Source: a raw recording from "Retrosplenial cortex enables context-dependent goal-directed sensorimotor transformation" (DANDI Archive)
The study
Thirsty head-fixed mice learn to lick for water within 1 s of a 3 ms deflection of one whisker, but only while one of two background noises plays (alternating every 20 trials). Licking after a 10 ms tone is always rewarded. The authors ask how context changes the flow of cortical activity from sensation to movement.

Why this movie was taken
It is one of many widefield sessions, not chosen for its content. Awake mouse PB177, left dorsal cortex through the cleared skull; jRGECO1a (line inferred), brighter means more population calcium. One dF/F panel, each pixel minus its 25th percentile, -4.3% (black) to +10.2% (white). Anterior right, lateral up, midline at bottom. Approximate atlas positions (x from left, y from top, %): whisker S1 (36,42), whisker S2 (34,26), auditory (26,18), tongue/jaw S1 (61,41), tongue/jaw M1 (74,52), anterolateral motor (80,66), whisker M1/M2 (70,81), retrosplenial (43,90). 200 frames, 0.15 s apart, each averaging 15 raw frames; pixels 27.8 µm. Pink noise (whisker not rewarded). Whisker deflections 2.9, 20.1 and 29.6 s (no lick response; the last is just before the end); tone 13.6 s, first lick ~14.0 s, water. Other movements are not listed. No haemodynamic, motion or bleaching correction; cells unresolved; top right corner is outside the brain.

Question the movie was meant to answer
Does cortical brightness change around the whisker deflections, the tone and licking, or at other times, and if so where and when?

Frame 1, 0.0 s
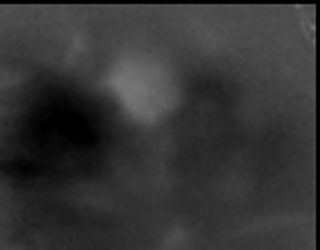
This is the left dorsal cortex of an awake, head-fixed mouse, with neurons expressing jRGECO1a, whose fluorescence rises as calcium enters firing cells. Each pixel pools many cell bodies and much neuropil, so it reports population activity, smoothed by the indicator's kinetics and the 0.15 s averaging. In other work, a whisker deflection reaches S1 and S2 through brainstem and thalamus within tens of milliseconds and can spread to whisker motor cortex, while licking engages tongue/jaw sensory and motor areas. Here pink noise signals that whisker deflections go unrewarded but the tone still pays, so the test is how far each signal travels toward movement.

Before any listed stimulus, the cortex is already unevenly active. A compact patch just anterior and slightly lateral to the whisker S1 centre is raised, probably the anterior barrel field or neighbouring face cortex. Posterior cortex behind whisker S1, probably including visual or parietal areas, sits near the bottom of its range, and a weaker low lies near tongue/jaw S1. Frontal motor areas show no focal rise. Spontaneous whisking or facial movement could drive the patch, as could internally generated activity. Without haemodynamic correction, the posterior low could partly reflect blood volume rather than quiet neurons.

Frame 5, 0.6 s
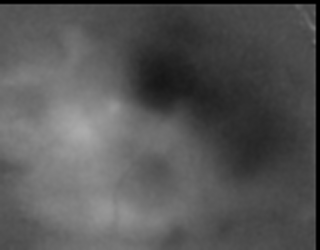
The cortex reorganises its activity within about half a second with no listed stimulus, so this is spontaneous or tied to unlisted movement. The patch first noted near anterior whisker S1 gives way by 0.2 s to one close to tongue/jaw S1, and by 0.3 s most of the region has quietened. Posterior cortex and a medial band near retrosplenial cortex then rise abruptly together by 0.5 s, along with a crescent between the whisker and tongue/jaw fields. Now posterior cortex is strongest, and signal has spread into medial parietal and probably limb or trunk sensory areas around a dimmer core. Face cortex and a strip toward tongue/jaw M1 are low.

This near reversal suggests opposing posterior-medial and orofacial networks, as seen in spontaneous cortical activity elsewhere, though whisking or posture changes could contribute. The posterior low filled briefly, returned, then reversed, each within about 0.15 s; that is faster than typical blood-volume changes, favouring neural calcium as the main source.

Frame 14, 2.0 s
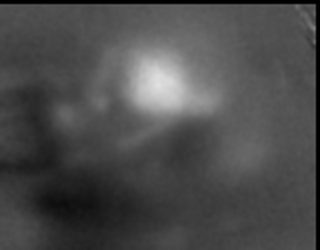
The orofacial somatosensory cortex fires a strong, focal burst almost a second before the first whisker deflection, so no listed stimulus evoked it. Its core, probably anterior barrel field or neighbouring nose and lip cortex, is still low at 1.5 s, holds a small active spot from 1.65 to 1.8 s, and one frame later is the brightest area at about 7%, with a weaker arm reaching tongue/jaw S1. Growth from a spot suggests local recurrent recruitment, while the sharp medial edge suggests an areal boundary. Sensory feedback from whisking, sniffing or mouth movement is a likely driver, but internal activation is possible. Frontal orofacial motor cortex rises only faintly.

Visual cortex starts to fall at 1.8 s, just before face cortex ignites, and is below its baseline during the burst, so it yields before the burst rather than only because of it. The posterior and medial areas are not one unit, however: at 1.5 s the medial band is low while lateral posterior cortex is raised. A fall over two frames is near what jRGECO1a allows once firing stops, if this line resembles Thy1-jRGECO1a mice, where half-decay is 110-180 ms (PMC6181368).

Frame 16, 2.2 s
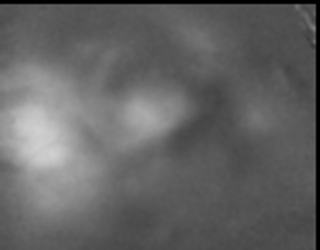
The cortex swings back from orofacial to posterior activity within about 0.15 s, still well before the whisker deflection. By 2.1 s the face-cortex burst has largely collapsed while posterior cortex, including a medial band, fills broadly from its low. By 2.2 s activity concentrates laterally, probably in visual cortex, and the medial band loses its focus, again separating the two areas.

A second population rises alongside it, just medial to the former burst core and probably in the anteromedial barrel field or adjacent face cortex. Its sharp anteromedial edge lies close to the earlier one, supporting an areal boundary. Simultaneous activity here and posteriorly shows that the opposition is not strict. A spontaneous state shift or movement feedback could drive both; near-simultaneous posterior filling favours shared input over a slow wave. Frontal motor cortex shows only a faint spot. The burst falls from about 7% to 2% in one frame, at least as fast as jRGECO1a decays in Thy1 mice (half-decay 110-180 ms; PMC6181368), so firing there must have stopped abruptly. Vessels show no displaced edges that would point to brain movement.

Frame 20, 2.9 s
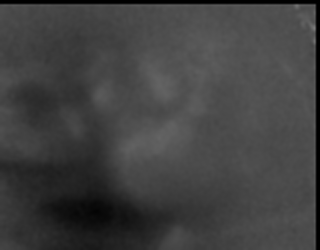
The posterior cortex winds down, then drops sharply around the whisker deflection. At 2.4 s, activity spreads medially into parietal and retrosplenial-side cortex as the lateral posterior focus weakens. Both then fade together until 2.7 s, leaving a fairly even cortex; this slower fall is compatible with less firing plus jRGECO1a decay. The active face-cortex population shrinks to a narrow medial strip.

By 2.9 s the posterior-medial cortex has plunged, deepest lateral to retrosplenial cortex. The drop goes well below baseline in one frame, so ongoing firing was probably withdrawn there in a network state change; it is too fast for blood volume, and no displaced vessel edges suggest brain movement.

A small, faint spot now stays up close to whisker S1 and S2 while its surroundings fall. Its place and timing fit an early whisker response, since this frame includes only about the first 0.1 s after the deflection, but similar weak spots persist in face cortex and near the midline. Spontaneous activity therefore remains possible. Frontal motor cortex shows no focal rise, so nothing yet indicates spread toward movement.

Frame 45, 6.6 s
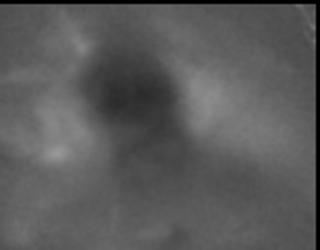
The whisker S1 and S2 answer the deflection briefly, and activity then spreads before the cortex returns to its own cycling. At 3.0 s an elongated focus runs from whisker S1 to S2, up about 2.6% in S1 within one frame while visual and face cortex on either side stay low or fall; near-simultaneous S1 and S2 recruitment is known for whisker input (PMC6972923). A medial band near retrosplenial cortex refills with it. One frame later limb S1 reaches almost 5% and frontal motor cortex rises broadly, without a distinct focus, fading over the next half second. A startle or paw movement could explain this second stage, since no lick followed; spontaneous rebound is an alternative.

Visual cortex stays low until about 4.5 s. Anterior barrel or face cortex then bursts to about 7% at 5.25 s together with visual cortex and again at 5.55 s, interrupted by a deep medial low at 5.4 s. By 5.9-6.0 s the pattern flips, with posterior-medial cortex raised and orofacial cortex deeply low. Now tongue/jaw S1 is active, with a weaker arm toward tongue/jaw M1, while whisker S1 and S2 stay low and visual cortex is raised. A small auditory focus accompanies it without a tone. The orofacial areas are therefore separable. An unlisted mouth movement or internal drive could explain this.

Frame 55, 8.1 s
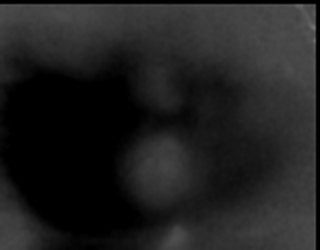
The cortex passes through another orofacial sequence into a broad low, again with no listed stimulus. Tongue/jaw S1 drops out at 6.75 s, returns at 6.9 s together with face cortex, then shrinks by 7.0 s as whisker S1 and frontal-medial cortex dim. At 7.2 s activity has moved posteriorly into probable anterior barrel or face cortex, peaking near 9% at 7.35 s close to the 2.0 s burst, so this population is repeatedly recruitable. A small spot close to whisker S1 and a weak frontal motor rise accompany it; self-generated whisking or facial movement could explain the set.

Visual cortex stays raised until 7.2 s, then falls as face cortex ignites, as at 2.0 s. The burst fades by 7.8 s, flares briefly again at 7.95 s, and now whisker S1 and posterior-medial cortex reach the display floor, hiding the true depth. A rounded island, probably limb S1, stays relatively higher, perhaps from movement feedback. The low arrives within one frame with no displaced vessel edges, so a brief collective withdrawal of firing fits better than blood volume or brain movement, though neither was measured directly.

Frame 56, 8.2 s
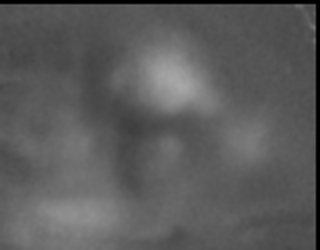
The cortex rebounds from the broad low within one frame, and orofacial sensory and motor areas become active together, with no listed stimulus. The strongest population lies in probable anterior barrel or face cortex, where a faint strip had already stayed above its surroundings at 8.1 s. It extends toward tongue/jaw S1, while a separate, weaker focus appears close to tongue/jaw M1, a clearer motor partner than in the earlier bursts. Whisking, sniffing or mouth movement probably drives this pairing through sensory feedback and motor output, but one frame cannot show which area led. Whisker S1 remains relatively low.

Posterior-medial cortex rises too, strongest in a band lateral and posterior to retrosplenial cortex, so it can be active alongside face cortex rather than opposing it. Recovery this wide and fast suggests that much of the cortex resumed firing nearly in step, as in a brief state change. Blood volume is too slow to produce it and displaced vessel edges are absent, although the uncorrected recording cannot exclude every optical contribution. The focal orofacial peaks are the firmest evidence for local recruitment.

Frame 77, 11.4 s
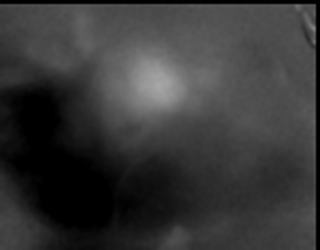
The orofacial and posterior cortex continue to alternate, ending in another face-cortex burst over a deep posterior low, all before the tone and with no listed stimulus. Face cortex, tongue/jaw S1 and tongue/jaw M1, active together at 8.2 s, drop together one frame later and stay low at 8.7 s, which supports coordinated sensory and motor activity. Visual cortex forms a focus meanwhile, then falls by 8.9 s. Probable limb S1 rises as one compact area, peaking near 5% at 9.15 s and mostly spent by 9.6 s, when tongue/jaw S1 takes over; posture or paw movement may have driven it.

Visual cortex swings from a deep low at 9.9 s to strong activity that builds from 10.2 to 11.1 s, alongside a weak tongue/jaw S1 focus and a local low in limb S1 at 10.8 s. Now visual and medial parietal cortex sit at the display floor while anterior barrel or face cortex peaks, repeating the opposition of 2.0 s and 7.4 s. Self-generated whisking or facial movement remains a likely driver. The posterior low forms in one frame, so rapid loss of firing is more plausible than blood volume.

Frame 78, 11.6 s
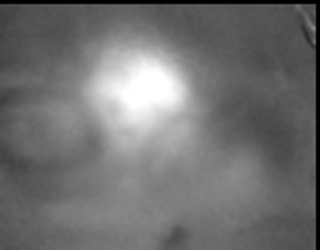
The face-cortex burst grows within one frame into the strongest activity so far, about 2 s before the tone and with no listed stimulus. Its core, in probable anterior barrel or face cortex, now reaches the display ceiling, hiding the true peak. The burst spreads posteriorly through whisker S1 toward S2, while its anterior edge holds at nearly the same place, again suggesting an areal boundary.

A weaker focus rises between whisker M1/M2 and anterolateral motor cortex, while tongue/jaw S1 and M1 show no comparable peak. This set fits self-generated whisking better than mouth movement, although internally driven sensorimotor activity is possible.

Posterior-medial cortex simultaneously climbs from the floor to a moderate level, so the opposition again breaks down and much of the cortex is recruited at once. A uniform offset cannot explain it, because lateral frontal cortex barely changes and the burst stays focal; displaced vessel edges, which brain movement would leave, are absent.

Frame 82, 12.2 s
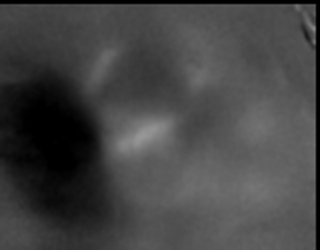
The face-cortex burst breaks up into two narrow active bands while posterior cortex shuts down, still before the tone. The burst core falls by more than half at 11.7 s, returns at 11.8 s, then is largely lost by 12.0 s and lies low now. Two pulses of firing would explain that dip and return, since jRGECO1a has time to decay partly between them.

One surviving band follows the medial side of whisker S1, and a fainter one lies near S2 and its border with auditory cortex. Both hold position as they dim, as expected for jRGECO1a decay. They could be linked S1 and S2 populations sharing a face or whisker representation, which the two areas connect reciprocally in other work, but this is a guess.

Visual cortex falls from 11.7 s in steps to the floor, ending sharply against S1, while medial parietal cortex holds until the last frame and then drops. The area-bounded edge and different timing favour reduced firing in separate areas over an offset. Frontal motor cortex shows only weak spots.

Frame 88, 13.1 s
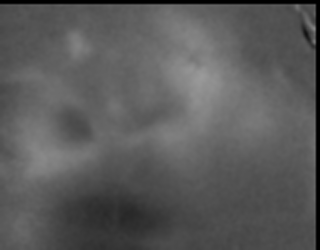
The posterior cortex abruptly recovers, then activity builds around tongue/jaw S1 and in part of auditory cortex, all before the 13.6 s tone. Posterior cortex climbs from the floor in one frame by 12.3 s, leaving a small low behind whisker S1. Renewed firing could raise jRGECO1a that fast, whereas blood volume could not, so the preceding low was probably a short pause in posterior activity. The band along whisker S1 hardly changes at that step, which argues against a uniform offset, then fades by 12.6 s, consistent with indicator decay.

From 12.8 s, tongue/jaw S1 and adjoining lateral face cortex brighten progressively, with a weak extension toward tongue/jaw M1, probably reflecting mouth or facial movement. A compact auditory spot appears at 12.9 s and persists; the tone cannot have evoked it, but the background noise or self-made sound might. Visual cortex now splits into a rounded low and an active flank, while cortex near retrosplenial newly dims, so these posterior areas are again separable.

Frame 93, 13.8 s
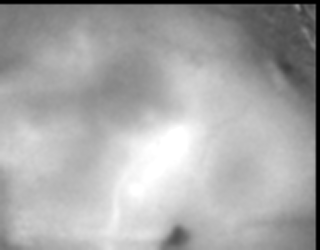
The cortex answers the tone in auditory cortex within about 0.2 s, then almost everywhere, before the first lick registers near 14.0 s. The earlier auditory spot had faded by 13.3 s, so its return at 13.7 s, larger and at nearly the same site, up about 4% in one frame, fits a tone response, although similar spots also arose without a tone. A midline band near retrosplenial cortex strengthens in the same frame by a similar amount and was faintly up at 13.5 s, so auditory cortex did not clearly lead it.

By 13.8 s most of the cortex has brightened, and an oblique band through probable limb and trunk S1 reaches the display ceiling. Paw or postural movement as the mouse prepares to lick could drive this, with arousal adding the broad rise. Tongue/jaw S1 and frontal cortex rise too, without a distinct licking focus. Whisker S1, which dipped focally at 13.3 s, stays relatively low, so recruitment is uneven. A sharp vessel-like line and altered outer edge suggest brain movement inflates the jump, most likely along the midline: in a calcium-insensitive control mouse that region also brightened by over 4% between tone and first lick, whereas limb S1 rose less than 2%.

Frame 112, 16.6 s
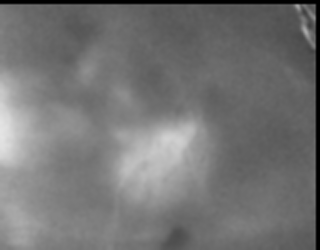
The cortex narrows its broad tone response into sustained, focal sensory activity during the licking and water period. The general rise has partly fallen by 14.4 s, then partly recovers as probable limb S1 climbs again to the display ceiling at 14.7 s, and limb S1 is still active now. Its compact shape and size favour neural activity, because a calcium-insensitive control mouse changed by under 2% there while drinking; paw or postural movement could keep driving it. A weaker focus near tongue/jaw S1 stands out from 13.9 to 15.3 s, consistent with mouth feedback, then fades. Tongue/jaw M1 and anterolateral motor cortex show no distinct focus; they hold a plateau to about 15.2 s, then decline.

Fine dark vessels emerge within limb and tongue/jaw S1 from about 14.9 s, clearest at 15.3 s, so delayed vessel dilation, a usual consequence of activity, may absorb some signal; motion could also reveal them.

A strip near the S2-auditory border persists and a small whisker S1 spot appears at 16.2 s without a deflection, perhaps from whisking. Far-posterior, probably visual, cortex rises separately then and is only partly reduced now.

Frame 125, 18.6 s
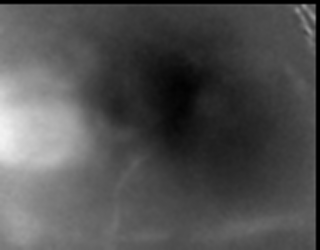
The cortex shifts from limb-related to visual activity as drinking-period recruitment winds down, with no listed stimulus. Limb S1 fades over about a second, compatible with reduced firing and jRGECO1a decay. By 18.0 s its formerly active anterior part has become a local low; delayed vessel dilation could cause that undershoot, though reduced firing is also possible.

Probable visual cortex intensifies by 17.0 s, then holds a rounded anterior edge through the rest of the interval. This sustained, area-bounded activity suggests a visual area recruited by arousal, body movement or visual input.

Small foci near whisker S1 at 17.7 s give way to a compact patch in probable anterior barrel or face cortex by 18.3 s, perhaps from whisking. Within 0.3 s, face, tongue/jaw and lateral frontal cortex then fall steeply, reaching well below baseline in face cortex, while visual cortex stays high. That repeats the posterior-orofacial opposition and rules out a uniform offset. A fall over two frames suits an abrupt stop in firing and is too fast for blood volume; no displaced vessel edges suggest brain movement.

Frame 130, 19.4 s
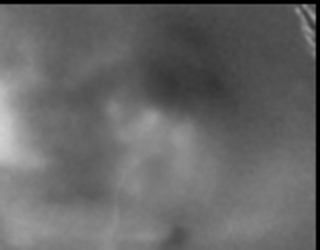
The visual cortex disengages, and somatosensory cortex is then recruited in its place, still 0.7 s before the next whisker deflection. From 18.8 s visual activity withdraws over about half a second toward the far-posterior cortex, a pace compatible with falling firing and jRGECO1a decay. A curved band across whisker S1 toward S2 flares at 18.8 s but is mostly gone one frame later, perhaps from a brief whisk.

At 19.2 s lateral face cortex reaches the floor, and the low curves around probable limb S1, which stays higher, as at 8.1 s. Within one frame the cortex rebounds. Limb S1 is now raised around a dimmer centre, with three foci along its lateral side, one close to whisker S1. Paw or whisker movement could drive them, but no deflection did. The dip and rebound each take one frame, too fast for blood volume, and the separate foci favour local firing over a shared optical change. Frontal motor cortex recovers without a distinct focus.

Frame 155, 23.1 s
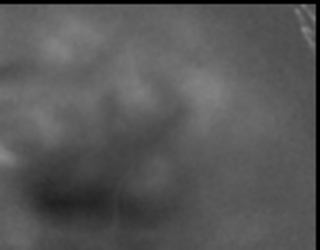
The limb S1 first completes the recruitment begun at 19.4 s, filling as one compact area above 5% at 19.5 s and fading by 20.0 s, probably with paw or postural movement. Visual cortex forms a focus behind whisker S1 from 19.7 s that persists past the deflection, so its disengagement was temporary.

Whisker S1 and S2 brighten modestly at the 20.1 s deflection, S1 by about 2%, but the whole cortex and a medial band rise too, so the whisker response is weak and only partly local. One frame later limb S1, tongue/jaw S1 and frontal motor cortex rise, the order seen after the first deflection, and soon fade. Frontal areas form no distinct focus, matching the absence of licking. Startle or paw movement could again explain the second step, but spontaneous activity is not excluded.

Sensory populations then keep trading activity: face cortex bursts at 20.7 s, more medially at 21.3 s, tongue/jaw S1 at 21.8-21.9 s, and face cortex again at 22.5 s. This repeated switching suggests separable populations, perhaps driven by whisking or mouth movement. At 21.9 s visual activity narrows to a border arc around a low. Now medial posterior cortex is low while face, tongue/jaw and probable auditory cortex are mildly raised, again separating medial from lateral posterior areas.

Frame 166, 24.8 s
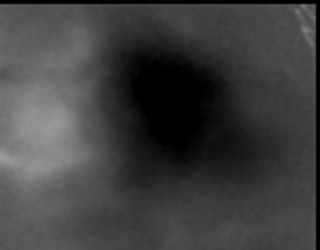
The orofacial cortex swings from a run of bursts into a deep low while visual cortex activates, with no listed stimulus. The medial posterior low lifts by 23.3 s, and visual cortex dips at 23.4 s; the two trade places by 23.7 s, again showing they are separable. Face cortex forms a focus first, at 23.6 s, tongue/jaw S1 follows at 23.7 s, and both peak together near 4% at 23.9 s. Tongue/jaw S1 stays active alone at 24.0 s, then face cortex returns as a curved patch at 24.15 s. The areas therefore alternate and overlap rather than one leading, as changing whisker and mouth movements or reciprocal recruitment could produce.

By 24.3 s both foci are gone and medial posterior cortex is deeply low; it then recovers, and now face cortex and tongue/jaw S1 reach the floor, with a weaker low toward tongue/jaw M1. Visual cortex is raised, repeating the 18.6 s opposition and arguing against a uniform offset. The low overlaps the recently active areas and deepens over three frames, so withdrawal of firing is plausible, with early vessel dilation perhaps deepening it. Whisker S1 lies on its dim flank.

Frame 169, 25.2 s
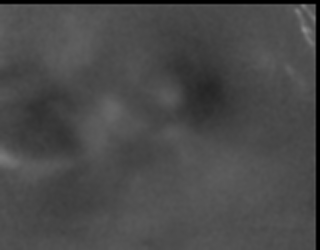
The orofacial cortex recovers from its deep low while visual activity falls, leaving a nearly even cortex with no listed stimulus. Face cortex refills over about 0.45 s, from its posterior and medial sides toward tongue/jaw S1, where a residual low remains. Tongue/jaw M1 stays low until 25.1 s, then recovers too. This graded return favours resumed firing more than a single motion jump, though blood volume may contribute.

Visual cortex fades from its centre first, leaving an active rim by 24.9 s, as at 21.9 s; the core may be primary visual cortex and the rim higher visual areas. At 25.1 s two foci stand along its anterior border, one at whisker S1, and both dim in place as weaker foci emerge in face cortex. This could be an anteriorly spreading wave or separate recruitment by a brief whisk; no deflection occurred. Frontal motor cortex returns without a distinct focus, so this looks like resetting rather than licking-related drive.

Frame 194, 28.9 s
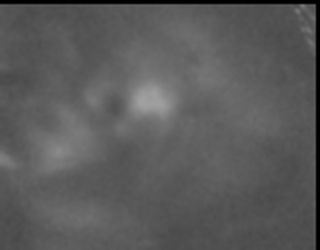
The orofacial cortex passes activity among neighbouring sensory populations and ends in another compact face-cortex burst, 0.7 s before the last whisker deflection and with no listed stimulus. Face cortex rises briefly at 25.65 s, dips, and bursts to about 4% at 25.95 s while whisker S1 stays low behind it. It falls back within one frame, and tongue/jaw S1, already recovered from its low, holds a focus until 26.7 s. Two foci then appear at 27.0 s, in whisker S1 near S2 and in face cortex. Face and tongue/jaw cortex are broadly raised around 27.9-28.1 s, lateral whisker S1 follows at 28.4 s, and activity now concentrates in probable anterior barrel or face cortex. Self-generated whisking and mouth movement could drive this; foci appear in separate places rather than sliding continuously, which argues for switching between populations more than one travelling wave.

The whisker S1 centre is now a small low flanked by weak foci, so the coming deflection meets an uneven baseline.

Visual cortex dips at 26.1-26.6 s but is raised from 27.8 s, alongside face cortex, so the two are not opposed here. A medial posterior band near retrosplenial cortex falls separately at 27.0 s and later recovers, though blood volume may contribute. Frontal motor cortex shows only a weak, diffuse rise.

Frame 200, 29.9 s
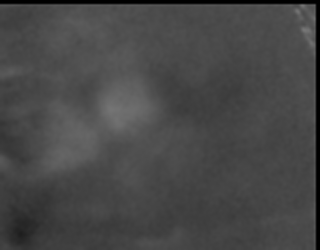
The whisker S1 now gives a small, local response to the last deflection, weaker than the one at 3.0 s but less mixed with surrounding activity. At 29.6 s, the deflection frame, whisker S1 has no focus; by 29.7 s a compact spot appears at the centre that was low at 28.9 s, rising to nearly 2%, and by 29.9 s it has widened into a rounded patch. The timing, place and growth fit thalamic input recruiting one barrel column and then its neighbours through cortical connections, with the indicator's rise and frame averaging delaying the visible peak. Similar spots arose without deflections, so one trial is not proof, although local rises at this site have followed all three deflections. S2 and frontal motor cortex show no distinct focus, and limb S1 does not rise as it did after the earlier deflections. This agrees with no lick response, but the recording ends too soon to exclude later spread.

Beforehand, the face-cortex burst moved laterally at 29.1 s as limb and medial tongue/jaw S1 dipped; an oblique band replaced that low by 29.4 s and faded after 29.6 s. Visual cortex stayed raised, while medial posterior cortex fell separately, perhaps partly through blood volume.

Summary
Dorsal cortex works here as a set of sensory and motor populations that stay active without a stimulus, so each deflection or tone arrives on a shifting baseline. Pooled jRGECO1a calcium showed probable anterior barrel or face cortex bursting at 2.0, 5.3-5.6, 7.4 and, most strongly, 11.4-11.6 s, with tongue/jaw S1 active separately at 6.6 s. Posterior cortex fell with some face bursts (2.0, 11.9 s) but rose with others (5.3, 8.2, 11.6 s), so they are not consistently opposed. Whisking or mouth movement probably drove some bursts.

The first deflection was followed by a whisker S1-S2 focus at 3.0 s, then limb S1 and broad frontal activity. The tone at 13.6 s was followed by auditory and midline activity at 13.7 s and a broad rise at 13.8 s, before the first lick. Probable limb S1 then stayed active through much of the drinking period, giving way to visual cortex by 18.6 s. Orofacial and visual areas kept trading activity until whisker S1 brightened after the last deflection (29.7-29.9 s). Most one-frame swings are too fast for blood volume and show no displaced vessel edges; brain movement is better supported around licking.

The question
Yes for the stimuli, within limits; brightness also changed throughout without listed stimuli. The first deflection gave a whisker S1-S2 focus at 3.0 s, followed at 3.15 s by limb S1 and a diffuse frontal rise. At 20.1 s whisker S1 and S2 rose weakly within a broader rise, again followed by limb, tongue/jaw and frontal cortex; at 29.7-29.9 s whisker S1 rose alone. These local rises, taken together, exceed most spontaneous steps at that site, though single similar ones occurred without deflections. The tone gave an auditory focus and a midline rise at 13.7 s, widespread brightening at 13.8 s, then sustained limb S1 and a weaker tongue/jaw S1 focus during licking. Motor areas joined the broad rise but formed no distinct licking focus. Movement may inflate the midline part: in a calcium-insensitive control mouse it brightened similarly between tone and lick. With one context, three deflections, one tone and 0.15 s frames, the movie cannot show a context effect or the order of fast cortical flow.

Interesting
1. Face cortex and tongue/jaw S1 repeatedly burst separately, together or in alternation (6.6-7.4, 20.7-22.5, 23.6-24.2 s). They may follow distinct whisker and mouth movements, or recruit each other. I am confident they are separable, unsure of the cause. Face video, faster imaging and local silencing of one area would separate these.

2. Visual cortex sometimes kept an active rim or border arc around a dim core (21.9, 24.9 s). The core could be primary visual cortex and the rim higher visual areas, disengaging at different times. Confidence is low to moderate, because blood volume could shape the core. Retinotopic mapping with haemodynamic correction would test it.

3. Limb S1 was recruited just after the first two deflections and outlasted the broad tone response by more than 2 s, then its anterior part fell below its surroundings by 18.0 s. Startle, paw or postural feedback, followed by vessel dilation, could explain this. I am fairly sure of the persistence, since limb S1 changed by under 2% in the control, and unsure of the undershoot. Paw tracking, a calcium-independent reflectance channel and unrewarded tones would help.

